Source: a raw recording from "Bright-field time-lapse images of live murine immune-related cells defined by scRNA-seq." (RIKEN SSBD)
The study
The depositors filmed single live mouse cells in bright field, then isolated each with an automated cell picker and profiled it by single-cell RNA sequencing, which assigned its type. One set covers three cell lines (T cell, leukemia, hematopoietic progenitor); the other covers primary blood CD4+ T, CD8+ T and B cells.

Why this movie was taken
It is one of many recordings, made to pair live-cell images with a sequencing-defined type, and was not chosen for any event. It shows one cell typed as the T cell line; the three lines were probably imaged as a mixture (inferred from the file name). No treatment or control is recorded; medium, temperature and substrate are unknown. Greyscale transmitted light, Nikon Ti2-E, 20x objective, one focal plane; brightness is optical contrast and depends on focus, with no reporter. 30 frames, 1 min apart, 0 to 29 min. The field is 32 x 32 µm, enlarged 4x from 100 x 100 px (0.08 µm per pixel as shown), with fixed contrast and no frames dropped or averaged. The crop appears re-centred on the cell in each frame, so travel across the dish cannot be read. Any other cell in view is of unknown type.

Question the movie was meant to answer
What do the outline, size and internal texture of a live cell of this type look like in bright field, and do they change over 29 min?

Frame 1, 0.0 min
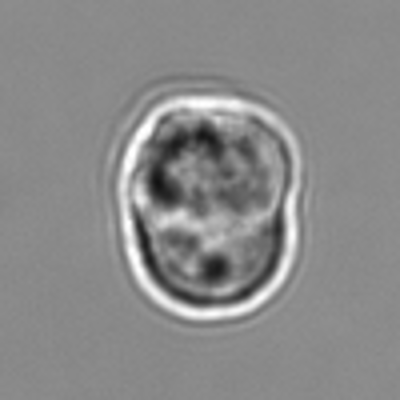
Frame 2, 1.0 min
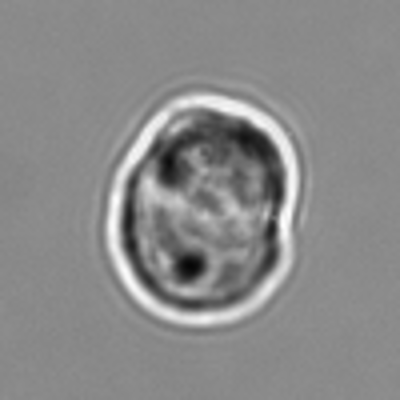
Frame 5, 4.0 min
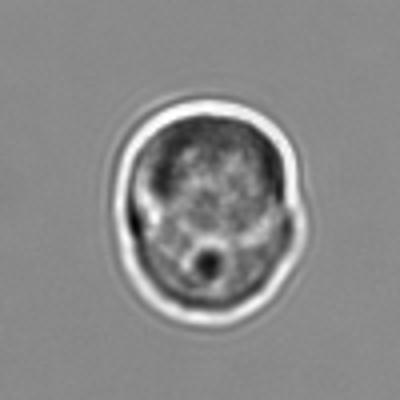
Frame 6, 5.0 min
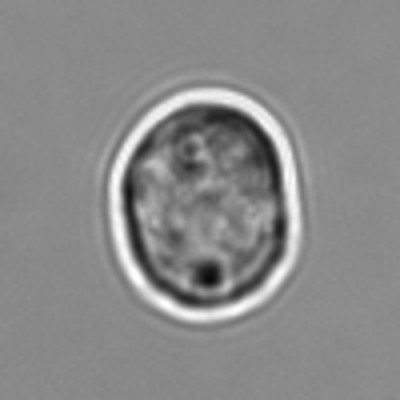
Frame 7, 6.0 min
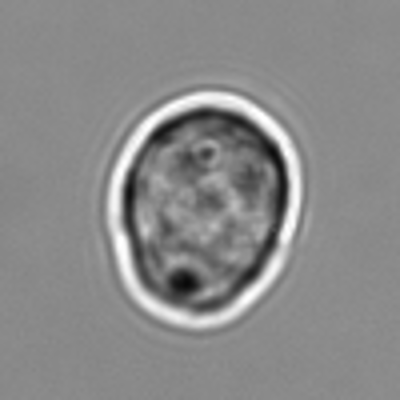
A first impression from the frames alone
The main notch returns at about the same site in the cell's own frame after the cell has turned. Seen: the notch at 0-4 min, the dip at 8-10 min and the sharp pinch at 11-12 min all lie on the same side of the compact body, roughly 65-100° from it by eye, although the body itself moves from one end of the field to a flank between 4 and 11 min. The notch relaxes fully at 5 min and comes back at this site. This differs from the notes, which describe contractile patches forming at different sites; that may hold only for the milder dents. Inference: the cell may keep a marked cortical zone, such as a neck between a nucleus-bearing body and a uropod-like cap, that tightens and relaxes repeatedly. Alternatively, a fixed groove in the cell surface comes into and out of profile as the cell tilts.

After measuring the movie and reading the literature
A T cell pinches twice at similar site
One mouse T cell showed an inward notch twice, about seven minutes apart, and although its contents had turned in between, the second notch lay within about 20 degrees of the first as measured from an internal landmark; with only two events in one cell this could be chance, or a crease rolling into view.

What cannot be tested comes first. No cortical label, z-stack or inhibitor exists, so the cause of the notch is unknown; and the cell gives two bouts, so one return. Return to the same site by chance is not excluded: 12% if dents can form anywhere, 34% if only on the flanks.

Seen: a rounded mouse T-line cell with a dark inclusion near one end has an inward notch at 0-4 min and again at 11-12 min, 0.19-0.37 µm deep, in 7 of 30 frames. It holds at three smoothing scales and after re-sampling to native pixels with added noise, although most depths are about a native pixel or less. The outline is free of it at 5 min. The reported dip at 8-10 min is not above background.

Between bouts the contents turned clockwise: dark body, ring and texture agree in direction. The notch moved by about 74° in the image, but only from 100° to 78° relative to the body, and by 10-24° after texture correction. It drifted 27° within bout 1 alone. A similar site in the cell's own frame is therefore a fair, loose description of these two events.

Two causes remain close. Brief constriction at the shoulder between the main lobe and the cap fits bout 2, when length and width fell together (-0.65 and -0.71 µm) and then recovered. A standing crease rolling into profile fits the end of bout 1, when length rose 0.78 µm and width fell 0.19 µm, and fits the dark body lying nearer the centre in every notch frame. A crease is visible by eye, but its intensity profile does not mark notch frames cleanly and there is no two-sided waist.

Other cells do not repeat it: 0 of 4 measured. Three dent often with no site preference, though their interiors track poorly; one does not dent by this measure.

Processing: re-centring removes travel but not the angle between notch and body; fourfold enlargement smooths but did not create the notches in the re-sampling test. The single focal plane, a projection-like view, could make a tilt look like a constriction, and a focus shift could change outline size. No averaging was applied.

The record does not describe this and no paper was found. The nearest opened paper is on swimming fly fat body cells with belt-like squeezing; RhoA-driven contractions of non-adhering cells can be placed by the spindle. What remains new is one possible return of a relaxed notch in a turned cell, which is a lead only.

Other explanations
1. Permanent groove or lobe boundary rolling into profile, about 40%. For: body radius, and length changes of the predicted sign at all three transitions. Against: width changes of 0.7-1.0 µm in bout 2. Body contrast does not decide (89-130 in notch frames, 92-143 in frames 6-16 without). Would produce the same-site return with no cortical memory. 
2. Coincidence of site: chance 12% for uniform sites, 34% for flank-only sites; three other denting cells show no site preference. About 50% as the account of the site match if the notches are active. 
3. Geometry: flanks of an elongated cell are flattest at about ±90° from an end landmark. Explains the 8-10 min 'dip' and much of the angular match; does not explain the depth, or why the same flank was deep twice (opposite flank at most 0.03 µm at standard smoothing; 0.06 in the noise test), though the latter is a 1 in 2 event. 
4. Regressing furrow or late mitosis: under 10%. The outline is larger than in other cells (204 against 121-169 µm²), but lobes are unequal, no mitotic figure is seen and the notch opens and closes. 
5. Processing artefact: under 5% for the notches; the length/width changes may include focus shift.

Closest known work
Nearest: PMC12148041 (opened, passages). Swimming Drosophila fat body cells show actin waves and 'belt-like squeezing' of the cell centre, with elongation and rounding cycles. Same: transient squeezing of an unattached cell. Differs: labelled actin, another cell type, stochastic moving waves; what sets the contraction site is named an open question. 
PMC2705188 (opened, passages): non-adhering cells including DT40 B cells contract via RhoA after microtubule loss; contractions start at multiple random locations in mitotic NIH3T3, but distal to the spindle in cyclin-B-arrested cells. Same: site can be biased by an internal structure. Differs: drug or arrest. 
PMC4328143 (opened, passages): belt-like constriction normal to the polarity axis in zebrafish stable-bleb cells. Differs: sustained, induced. 
PMC8982894 (opened, passages): travelling periodic contractions in mouse blastomeres. 
PMC5532237 (abstract only): blebs arise at concave membrane. 
Memory lead, unread: Bornens 1989, lymphoblast cortical oscillation (search 29 did not find it). 
Left as new: only a possible return of a fully relaxed notch to a similar place in a turned cell's own frame, n = 1 return.

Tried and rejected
Went against the reading: bout 1 ends with length up and width down, as for tilt; no clear two-sided waist; crease profile also strong in notch-free frame 14; projected area overlaps between notch frames (187-200 µm²) and frames 6-16 without (195-204); weak dark rim did not mark the notch; no site preference in other cells; 8-10 min dip not above background; flank-only chance 34%. 
Methods dropped: outer-mask contour with global darkest-spot search mis-picked the body; first segmentation of the other movies failed, redone in a check. The ring cannot be followed in frames 1-5 and 12-13, so it does not test the notch frames directly.

